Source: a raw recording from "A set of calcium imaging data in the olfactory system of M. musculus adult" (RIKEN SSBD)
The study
In vivo two-photon GCaMP imaging of the adult mouse olfactory system, from sensory neurons to mitral/tufted (M/T) cells. The collection was made to compare activity during nasal airflow (natural breathing, artificial sniffing or continuous flow) and during odors at several dilutions.

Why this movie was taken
It is one trial of a concentration series that also includes octylamine, other 'Pna' dilutions and a blank. The mouse is tracheotomized, with artificial sniffing at one cycle per 0.6 s (inferred). The odor is 'Pna' (probably phenethylamine) 1:300, inferred from the file label. GCaMP3, brighter when calcium rises, is imaged in M/T cells (dendrites in glomeruli, inferred). Both panels show the same 509 x 24 µm strip, 0.66 µm per pixel. Top: gray fluorescence, lightly smoothed. Bottom: dF/F against the mean of 48-53 s, 4 µm blur: black no change, red +30%, yellow +80%, white +150% or more, blue -25%, cyan -50%. 207 frames, 0.106 s apart, each the mean of 3 scans, cover 48.0-69.8 s of a 73 s recording. Stimulus times are not recorded; onset near 55 s is inferred from other sampled trials and may not hold here. There is no motion or bleaching correction, so shifts can mimic dF/F changes.

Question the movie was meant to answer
Does M/T fluorescence change during this odor trial, and if so where, when, in which direction, and with any relation to the sniff cycle?

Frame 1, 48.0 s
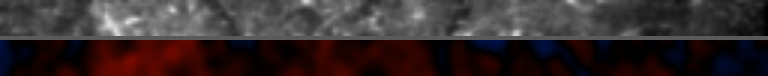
The strip probably crosses several glomeruli of the olfactory bulb, where sensory axons carrying one receptor type release glutamate onto the apical dendritic tufts of mitral and tufted (M/T) cells. GCaMP3 reports calcium that enters these tufts during synaptic input and back-propagating spikes, while periglomerular and other interneurons, themselves unlabelled as far as we can tell, restrain them. In other work, rhythmic airflow without odor drives sensory neurons, at least partly through mechanosensation (PMC7378796), so M/T cells can follow the sniff cycle without odor. Here tracheotomy separates nasal flow from breathing, and the 0.6 s artificial sniff sets the rhythm. The trial asks whether an amine, probably phenethylamine, excites or suppresses particular glomeruli on top of that rhythm.

At 48.0 s, presumably before odor, the M/T cells are not uniformly at rest. One brightly labelled, glomerulus-sized patch roughly 70 µm wide sits about 10% above its own baseline mean, the broader neuropil beside it is raised by about 4%, and both ends of the strip are at baseline. Because this moment lies inside the baseline window, the rise is probably ongoing or sniff-locked activity, although a small tissue shift could contribute. A single frame cannot separate these; the patch should rise and fall every five to six frames if sniffing drives it.

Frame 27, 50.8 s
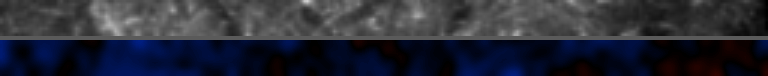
Before the expected odor, M/T calcium beats around baseline with the artificial sniff. The bright patch rises to about +5-12% at 48.5, 49.2, 49.8 and 50.3 s and falls about 7-10% below its mean between these highs, so by 50.8 s it is in a trough at about -6%. Five highs (with 48.0 s) spaced about 0.6 s apart leave little room for a slower rhythm, and the rise at 48.0 s was simply one of them.

Such a cycle fits sniff-locked drive: each artificial inhalation probably excites sensory axons, and calcium clears from the tufts between pulses. The middle neuropil keeps the same phase at roughly half to two thirds of the patch's swing, and the two ends of the strip and the region beyond the darker gap move only a few per cent, perhaps because glomeruli differ in airflow sensitivity.

The strongest rise shifts between territories from sniff to sniff, in the patch at 49.2 s and as large in the middle neuropil at 50.3-50.4 s. Sideways movement locked to the sniff is negligible, but tissue pulsation in depth could still contribute. An odor response must exceed this rhythm or outlast a cycle.

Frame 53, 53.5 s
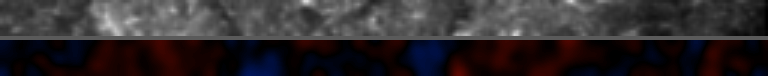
M/T tufts still follow the pre-odor sniff rhythm, with no sustained response. Calcium in the bright patch peaks at 51.0, 51.6, 52.1, 52.8 and 53.4 s (about +4 to +11%) and dips to about -6 to -11% at 51.3, 51.9, 52.4 and 53.1 s. The middle neuropil and the region beyond the darker gap share these highs at smaller size, as expected if one inhalation drives several glomeruli together.

Unbroken 0.6 s spacing makes sniff-locked drive the best reading. The falls within about 0.3 s do not require tissue movement, because purified GCaMP3 releases calcium with a half-time near 0.13 s at body temperature (from the off-rate in PMC4630588), although pulsation in depth may still add to them.

The dim end region beside the bright patch behaves a little differently. It sits 2-6% low through 52.3 s, misses the 52.1 s pulse, then reaches about +11% at 52.8 s together with its neighbours before settling. A slow drift in that glomerulus's own background drive could explain this, and a single such cycle is not a response.

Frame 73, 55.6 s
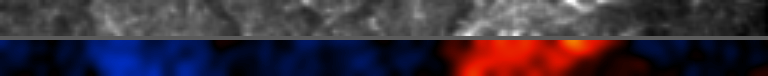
One glomerulus now responds, probably to the amine. The M/T tufts beyond the darker gap stay within about 7% of baseline through 55.5 s, then jump to about +26% within one frame at 55.6 s across roughly 80 µm, with a sharp oblique border. Their bright puncta brighten without moving, so synaptic drive and spiking fit better than a tissue shift. Only this stretch rises, as expected if receptors of one type bind the odor and their axons converge here. In other work phenylethylamine is the preferred ligand of the receptor TAAR4 and strongly drives a pair of dorsal glomeruli (PMC9352350). This glomerulus also responds strongly to octylamine in another trial of the series, so it is not selective for phenethylamine and its identity is a guess.

Before that, the bright patch and its neighbours keep cycling with the sniff: up at 53.9 and 54.6 s (about +8%), low at 54.2 and 54.9 s (about -9%), and only weakly up at 55.1 s. The patch's dip of 12-13% at 55.5-55.6 s falls at a usual trough and is only slightly deeper than its predecessors, so suppression is possible but unproven. Whether the new response outlasts one sniff is not yet visible.

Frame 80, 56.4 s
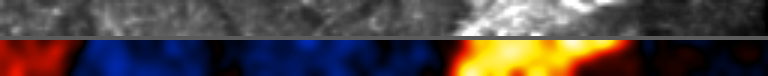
The odor response now outlasts one sniff and grows stepwise. In the responding glomerulus, M/T calcium climbs to about +54% by 55.8 s, slips to +42% at 56.0 s, then climbs again to about +85% by 56.4 s, with its brightest strands above +100%. The second climb follows the first by about one 0.6 s cycle and both fall at the phase of the pre-odor highs, so each inhalation probably delivers a fresh pulse of amine-driven input before the tufts and GCaMP3 have cleared the last. The borders stay fixed, arguging against a tissue shift.

At the opposite end of the strip, a second M/T region rises more slowly, from slightly low at 55.6 s to about +19%, perhaps through weaker-binding receptors.

Between them, the formerly bright patch and its neighbours stay below baseline, the patch deepest (about -17%) at 56.0 s. Its sniff highs still come at 55.7 and 56.4 s but now peak at -10%, so the whole cycle is lowered. In the blank trial the same territory keeps swinging through baseline, so this suppression belongs to the odor. Lateral inhibition is one candidate. Weaker glutamate input is at least as likely, because in other work suppressed M/T calcium signals were nearly always matched by suppressed glutamate in the same glomerulus (PMC8059884).

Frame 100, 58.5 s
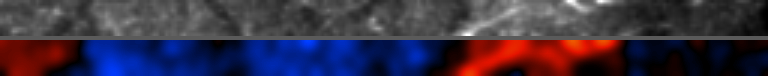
The responding glomerulus has passed its peak but keeps pulsing with every sniff. Its M/T calcium rises at each inhalation and falls deeply between them: peaks of about +70% at 57.0 s, +60% at 57.5 s and +43% at 58.2 s, separated by troughs of +52% (56.7 s), +40% (57.3 s), +31% (57.9 s) and +22% at 58.5 s. Both peaks and troughs sink, so the drive weakens sniff by sniff. Sensory adaptation, presynaptic inhibition of axon terminals or declining odor delivery could each do this. The remaining signal is strongest along bright dendrite-like strands and puncta, perhaps because these M/T processes stay more active or clear calcium more slowly.

The region at the opposite end reaches about +34% at 57.7 s, then falls to about +13%. Weaker-binding receptors or slower recruitment could explain the delay.

The neuropil between them remains suppressed. The formerly bright patch swings between about -4 and -16%, and the middle neuropil between -6 and -12%, both with pulses about half their pre-odor size. Sniff-locked drive therefore persists, but on a lowered mean and with less calcium per inhalation. Reduced sensory input would produce exactly this; inhibition of the tufts or their axon terminals could look the same.

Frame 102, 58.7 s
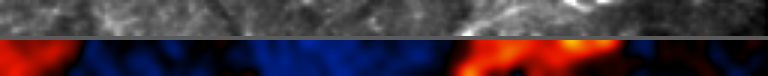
M/T tufts probably receive a fresh inhalation pulse here, on both the excited and the suppressed backgrounds. From 58.5 to 58.7 s, calcium in the responding glomerulus climbs again from about +22% to +31%, most along the same strands and puncta, while the region at the opposite end rises from about +13% to +22%. The formerly bright patch rises with them, from about 14% below baseline to only 5% below it. The timing matches the next high predicted by the 0.6 s cycle.

The neuropil between the patch and the responding glomerulus recovers little, from about -12% to -9%, and the dim end hardly changes. Such unequal recovery argues against a uniform depth shift, though local motion could contribute. Inhibition may be stronger in that middle neuropil, or its airflow drive weaker; the patch's rebound suggests its suppression leaves sniff-driven input largely able to get through.

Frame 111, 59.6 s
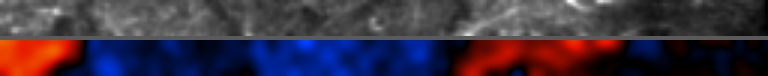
M/T cells in the two excited glomeruli now diverge: the early responder wanes while the late one is still recruiting. The early glomerulus reaches about +35% at 58.8 s, drops to +20% at 59.0-59.1 s, regains +36% at 59.3 s, then falls to about +16% by 59.6 s. The region at the opposite end barely dips at 59.1 s (about +29%) and climbs to about +50% by 59.4 s, still near +37% at 59.6 s. Slower recruitment of weaker-binding receptors fits, as does relief from inhibition. A slow rise can also come from the input itself, because in other work some glomeruli show slowly facilitating glutamate signals during odor (PMC8059884).

Highs near 58.8 and 59.3-59.4 s again match the 0.6 s sniff. The formerly bright patch just touches baseline at each, then falls to about 10% below it, so inhalation still drives it, while the middle neuropil stays about 8-12% low. The fall across several regions by 59.6 s is the ordinary end of a sniff pulse and lies within the speed of GCaMP3, so it does not by itself call for tissue pulsation.

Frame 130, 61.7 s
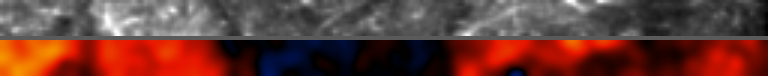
The odor probably switches off near 61.5 s, and M/T cells outside the two excited glomeruli abruptly brighten. Until then inhalation keeps pulsing the tufts: both excited glomeruli and the formerly bright patch are higher near 60.0, 60.6 and 61.2 s than at 60.3, 60.9 and 61.4 s. The patch's highs have already crept up to about +4-8%, while the middle neuropil stays 8-14% low.

Between 61.4 and 61.7 s, M/T calcium in the patch jumps from about -2% to +31%, its puncta brightening in place. The dim end, which barely joined earlier sniffs, rises to about +14% (about +20% in its most responsive part), and the middle neuropil recovers almost to baseline. The timing falls at a sniff high, but the rise far exceeds recent ones.

The same dim-end burst appears about 6 s after the early glomerulus's onset in the three other odor trials opened, despite onsets that differ by 0.6 s, whereas the blank shows only a brief, small rise near 61 s. That fits an offset response with release from suppression, although a pressure change at the valve may add to it. Offset responses are known in other bulb neurons (PMC3578271). The late glomerulus (about +49%) and the early one (about +23%) also rise, so suppression does not simply track their activity.

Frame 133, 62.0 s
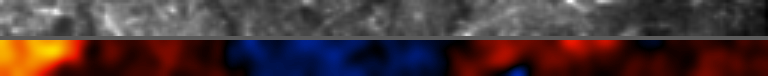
The first pulse after the presumed odor offset passes through the strip. M/T calcium in the formerly bright patch holds near +28-31% until 61.8 s, then falls to about +8% by 62.0 s, its puncta dimming in place. The early glomerulus drops to about +12%, the dim end to about +6%, and the middle neuropil slips back to about -7%. The patch's trough nevertheless stays above the -2 to -6% troughs of the preceding sniffs, so some relief from suppression remains.

The late glomerulus is slower. Its tufts climb from about +49% at 61.7 s to a peak near +63% at 61.9 s, when the patch is already falling, and are still near +56% at 62.0 s. Its input therefore continues briefly past the neighbours' pulse, either because odor lingers at its receptors or because its sensory neurons fire later in each sniff. Slow GCaMP3 decay could sustain a plateau but not this gain. The patch's fall within 0.2 s is close to the speed limit of purified GCaMP3 (half-time near 0.13 s, from PMC4630588), so tissue pulsation may contribute, but a rise in the late glomerulus while the patch falls argues against uniform dimming.

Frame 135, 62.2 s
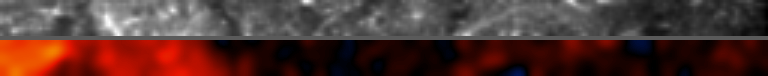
A second strong pulse reaches the formerly bright patch, so its M/T cells probably have regained airflow drive. The patch's calcium stays near +10% at 62.1 s, then jumps to about +24% by 62.2 s and is still climbing, its strands and puncta brightening in place. This rise follows the last by about 0.6 s, one sniff. The middle neuropil, still about 6% low at 62.1 s, crosses baseline in the same step, consistent with restored sensory input or lifted inhibition.

The late glomerulus does not join. It continues down from about +56% at 62.0 s to about +42%, still on the falling side of its own later-timed pulse, and the early one lies near +7%. Ending odor input with release of the neighbours fits both directions, though a lag of the late glomerulus within each sniff also contributes to the contrast. These opposite changes argue against uniform tissue movement, though the one-frame jump is fast enough that local motion may add to it.

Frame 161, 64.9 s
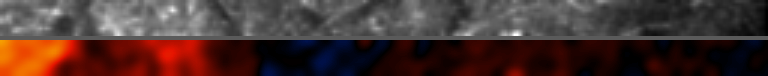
M/T cells in the formerly bright patch now run on a raised baseline with a larger sniff pulse than before odor. Their calcium peaks at every inhalation (about +31-36% at 62.3, 62.9, 63.6, 64.2 and 64.7 s) and falls to about +11-15% between, never returning to its pre-odor mean. The swing is about a third larger than before odor, so each inhalation moves more calcium as well as lifting the mean. Rebound after suppression or restored airflow drive fits; slow depth drift remains possible. The middle neuropil is released too: it crosses baseline with every sniff, reaching about +8-10% and dipping to between 0 and -4%.

The late glomerulus collapses to about +15% at 62.7 s, about a second after the presumed offset, wavers between +23 and +39%, then climbs to about +47% by 64.9 s. Its amine drive therefore fades and returns. Odor lingering in the mucosa or delayed recruitment of its tufts could explain this second wave. In the two weaker Pna trials the late glomerulus also dips and partly recovers, but has returned to baseline by 67-68 s. The early glomerulus settles to sniff pulses of about +1 to +15%, so its odor response has largely ended. Such glomerulus-specific timing argues against uniform tissue movement.

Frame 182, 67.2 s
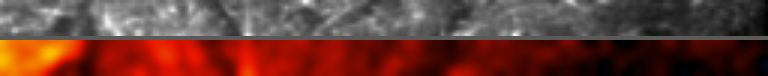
M/T cells between the two odor-excited glomeruli are in a strong sniff rhythm. In the formerly bright patch calcium peaks at about +23-26% at 65.4, 65.9, 66.5 and 67.2 s, with troughs that sink from about +8% to +2%, so its raised baseline is slowly settling. The middle neuropil follows in phase, from about -2 to +2% up to +12-18%, its pulses larger than before odor, so whatever suppressed it has probably largely lifted. These rates are within reach of GCaMP3, though pulsation may add to them.

The late glomerulus stays active and rises to a second maximum, with sniff peaks of about +54% at 65.5 s and +71% at 66.7 s and a trough of about +53% at 67.0-67.2 s. Its peaks now come about 0.2 s after its neighbours' peaks, whereas before odor they coincided, so at 66.8 s it is high while they are low. Its M/T cells probably receive persistent amine drive that arrives later in each sniff. Strong activity there alongside restored neighbours weakens the idea that it suppresses them. The early glomerulus remains near +2-11%.

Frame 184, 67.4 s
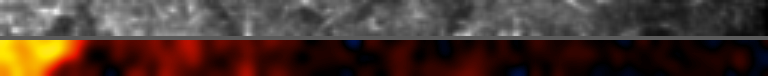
M/T cells in the late glomerulus peak again just after their neighbours, one sniff after they did so at 66.7 s. From 67.2 to 67.4 s, calcium in the late glomerulus climbs from about +53% to +68% behind an almost unchanged border. The middle neuropil falls from about +18% to +4%, and the formerly bright patch from +25% to +11%, both already past their own peak. The early glomerulus slips to about +4%.

This repeat, 0.6 s later, makes a sniff-phase difference more likely than chance drift, and the level at 67.2 s was a trough rather than waning drive. The late glomerulus follows its neighbours by about 0.2 s, a third of a cycle. Amine-driven input may arrive later in each inhalation than airflow input, perhaps because weakly stimulated sensory neurons take longer to fire; in other work, inhalation-linked glutamate onto M/T cells varies in onset latency and duration between glomeruli and odors (PMC8059884). The neighbours' fall is no faster than GCaMP3 can follow, and uniform dimming could not raise the late glomerulus.

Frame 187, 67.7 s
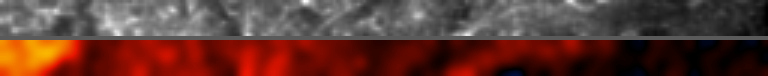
M/T cells complete another sniff cycle in which the late glomerulus trails its neighbours. Calcium in the late glomerulus declines from about +68% to +52% by 67.6 s and stays there at 67.7 s, behind a fixed border. The middle neuropil sinks to about +2% at 67.5 s, then rebounds to about +14%, and the formerly bright patch recovers from about +6% to +19%. This rise comes close to 0.6 s after the 67.2 s high, as expected if inhalation delivers a fresh pulse of sensory input.

The early glomerulus joins in step with them, reaching about +9% at 67.6 s and +12% at 67.7 s; its large odor response has ended, but its tufts still follow the sniff, through airflow or lingering amine. The dim end stays near baseline.

Rhythmic tissue tilt is a poor explanation for the contrast: the late glomerulus beat in step with the patch before odor, as it does throughout the blank trial, whereas a mechanical rhythm set by the same sniff should keep a fixed phase.

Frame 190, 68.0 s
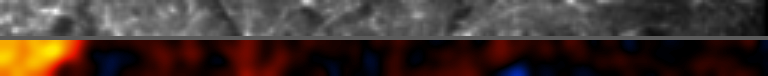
M/T cells repeat the offset rhythm for a third sniff: the late glomerulus peaks while the rest of the strip empties of calcium. Its tufts climb from about +53% at 67.7 s to +65% at 67.9 s and hold +63% at 68.0 s, behind a fixed border. Its sniff peaks are now slipping slightly, from about +71% at 66.7 s through +68% at 67.4 s.

The order of events is informative. The formerly bright patch and middle neuropil peak first, near +15-20% at 67.7-67.8 s, when the late glomerulus is still rising. They fall to about +10-12% at 67.9 s, as the late glomerulus peaks, and to about +3-4% at 68.0 s. The late glomerulus therefore lags by 0.1-0.2 s, better fitting input that reaches it at a later sniff phase than a simple tilt of the tissue. Inhibition recruited by its activity could deepen the neighbours' fall, but each sniff pulse ends this way with or without it.

The early glomerulus fades together with the other neighbours, from about +12% to +3%.

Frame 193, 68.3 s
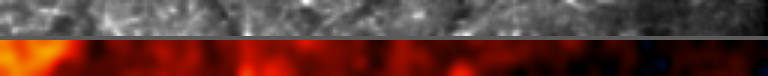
M/T cells outside the late glomerulus receive what is probably another inhalation pulse as the late glomerulus comes down from its third recent peak. Calcium in the late glomerulus is already slipping at 68.1 s (about +57%), while its neighbours remain in their trough near +3%, and reaches about +50% by 68.2-68.3 s behind the same border. The neighbours recover only afterward: by 68.3 s the formerly bright patch and the middle neuropil each reach about +15%, with puncta brightening in place. The early glomerulus rises weakly to about +10%, mainly beside the darker gap, and the dim end stays near baseline.

This high follows those at 67.2 and 67.8 s, fitting the 0.6 s sniff. A single rhythmic tilt explains the staggered timing poorly, though pulsation may add to it. Inhalation timing is unrecorded, but the late glomerulus started in step with its neighbours before odor and its delay has grown gradually to about 0.2 s, so it more likely lags than leads.

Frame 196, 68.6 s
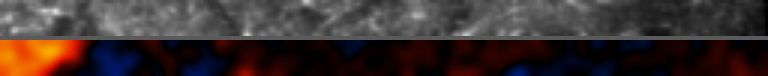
M/T cells in the late glomerulus miss or nearly miss a pulse while the rest of the strip loses its own. The late glomerulus stays flat at about +50% from 68.3 to 68.6 s behind its fixed border, where earlier sniffs brought a peak of +65-71%, so its amine-driven input probably persists but this pulse is much weaker.

Its neighbours hold most of their calcium until 68.4 s, then fall sharply. By 68.6 s the formerly bright patch is about 2% below baseline on average, with its lowest parts near -8%, its first trough below the pre-odor mean since the presumed odor offset, and the middle neuropil is near +2%. The early glomerulus drops from about +10% to +2%, so little odor response remains between sniffs.

Fading airflow drive after each inhalation explains these falls, and their speed is within reach of GCaMP3; renewed inhibition or tissue pulsation could deepen them. Uniform dimming alone would also lower the late glomerulus, which it does not.

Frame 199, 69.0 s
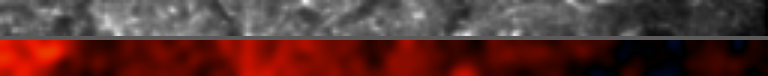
M/T cells between the two excited glomeruli probably receive another inhalation pulse while the late glomerulus sinks to its deepest trough in more than four seconds. Calcium in the late glomerulus falls steadily from about +49% to +28% by 69.0 s, behind its fixed border. Recent troughs stopped near +50%, and its last pulse was hardly visible, so amine drive there is probably waning; two weak cycles are not yet a firm trend.

The neighbours start to rise as it falls, weakly at 68.7 s and then sharply at 68.8 s. By 69.0 s the middle neuropil reaches about +16% and the early glomerulus about +9%, about 0.6 s after their last high, while the dim end stays near baseline. The formerly bright patch regains only about +11%, continuing a decline in its highs from +25% at 67.2 s, whereas the middle neuropil keeps its height. Adaptation or local inhibition could shrink the patch's pulses, as could decay of whatever raised its baseline, or slow depth drift.

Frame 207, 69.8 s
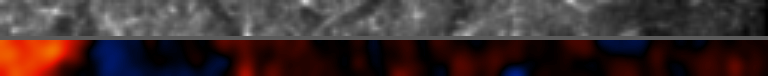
M/T cells complete the last sniffs of the movie with odor-driven calcium in the late glomerulus persisting but weaker. Its tufts climb from about +28% at 69.0 s to +41% at 69.2 s, fall back to +31% by 69.5 s and regain about +38% by 69.8 s, behind the same border. These highs are about 0.6 s apart, fitting the sniff. They fall well short of the +65-71% peaks of 66.7-67.9 s, so waning of its drive is now well supported. Declining amine or sensory adaptation could explain it.

The neighbours peak about 0.2 s before it: the middle neuropil drops to near +1%, returns to about +16% at 69.6 s, then fades to +4%, while the formerly bright patch swings between about +11 and -4%, close to its pre-odor range. Its highs have stopped shrinking, so its raised baseline after the presumed offset has essentially gone, and nothing here requires renewed suppression. Pulsation in depth may still add to these swings. The early glomerulus holds near +7% through the first trough, then follows the shared rhythm from +11% down to +3%.

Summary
Olfactory sensory axons excite mitral/tufted (M/T) tufts within glomeruli, and local interneurons restrain them. Before odor (48-55.5 s), M/T calcium swung about 10% around baseline with the 0.6 s sniff, in step along the strip. At 55.6 s one glomerulus jumped to +26%, then climbed in sniff-timed steps to about +85% by 56.4 s. It pulsed with each sniff while waning to about +1-15% after 62 s, perhaps through adaptation, presynaptic inhibition and odor offset. A second glomerulus at the opposite end recruited slowly, reaching +63% at 61.9 s. It fell to +15% at 62.7 s, returned to +71% at 66.7 s and was near +38% at 69.8 s. Between them, the formerly bright patch and middle neuropil were lowered by up to 17% and 14%, with sniff pulses about halved, consistent with reduced sensory drive or inhibition. Near 61.5 s the odor probably ended: the patch jumped to +31%, the dim end flashed to +14%, and the middle neuropil recovered over the next sniffs.

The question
Largely answered. M/T fluorescence changes, in both directions and in different places. The 58.5 s frame shows it best: the early glomerulus is raised, the opposite end is weakly raised and the territory between is suppressed. Sniff coupling is strong: about 90% of the patch's fluctuation before odor lies near 0.6 s, and the early response pulses at the same phase. In the blank trial the early glomerulus does not respond and the middle is not suppressed, so the main changes are odor-linked. The late region rises briefly to +20% even in the blank, so part of its signal may be airflow change or contamination. Three other odor trials repeat the early response and, about 6 s after it, the dim-end flash, which supports an odor pulse of about 6 s ending near 61.5 s. Sharp, fixed borders and negligible sideways movement argue against tissue shift as the sole cause. Exact latency and inhalation phase remain unproven because stimulus and inhalation times are unrecorded; motion in depth was not corrected.

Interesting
1. The late glomerulus beats in step with its neighbours before odor, then slips to about 0.2 s behind them by 66-69 s. In the blank it stays in step, so mechanical tilt is unlikely. Amine input may arrive later in the sniff than airflow input. Fairly sure of the lag, less of its cause. Record the sniff pump and a calcium-insensitive red label, and vary sniff rate.

2. The late glomerulus responds in two waves, dipping at 62.7 s just after the presumed offset and recovering by 64.9 s. Two weaker Pna trials also dip and partly recover, but return to baseline by 67-68 s, so lingering amine in the mucosa is a good candidate; rebound excitation remains possible. Measure odor with a photoionization detector and image sensory-axon calcium, varying pulse length.

3. Suppression begins with the early glomerulus's response, but in the middle neuropil it holds at about 10% while that response falls by more than half, and lifts only near the presumed offset. In trials labelled as more dilute Pna, the early glomerulus responds at least as strongly yet suppression is weaker. The early glomerulus is therefore unlikely to be the sole source. Odor-evoked loss of sensory drive fits, as in other work where suppressed M/T calcium nearly always came with suppressed glutamate (PMC8059884). Tentative, from single trials. Image glutamate release onto the suppressed tufts, activate each glomerulus optogenetically and block GABA receptors locally.

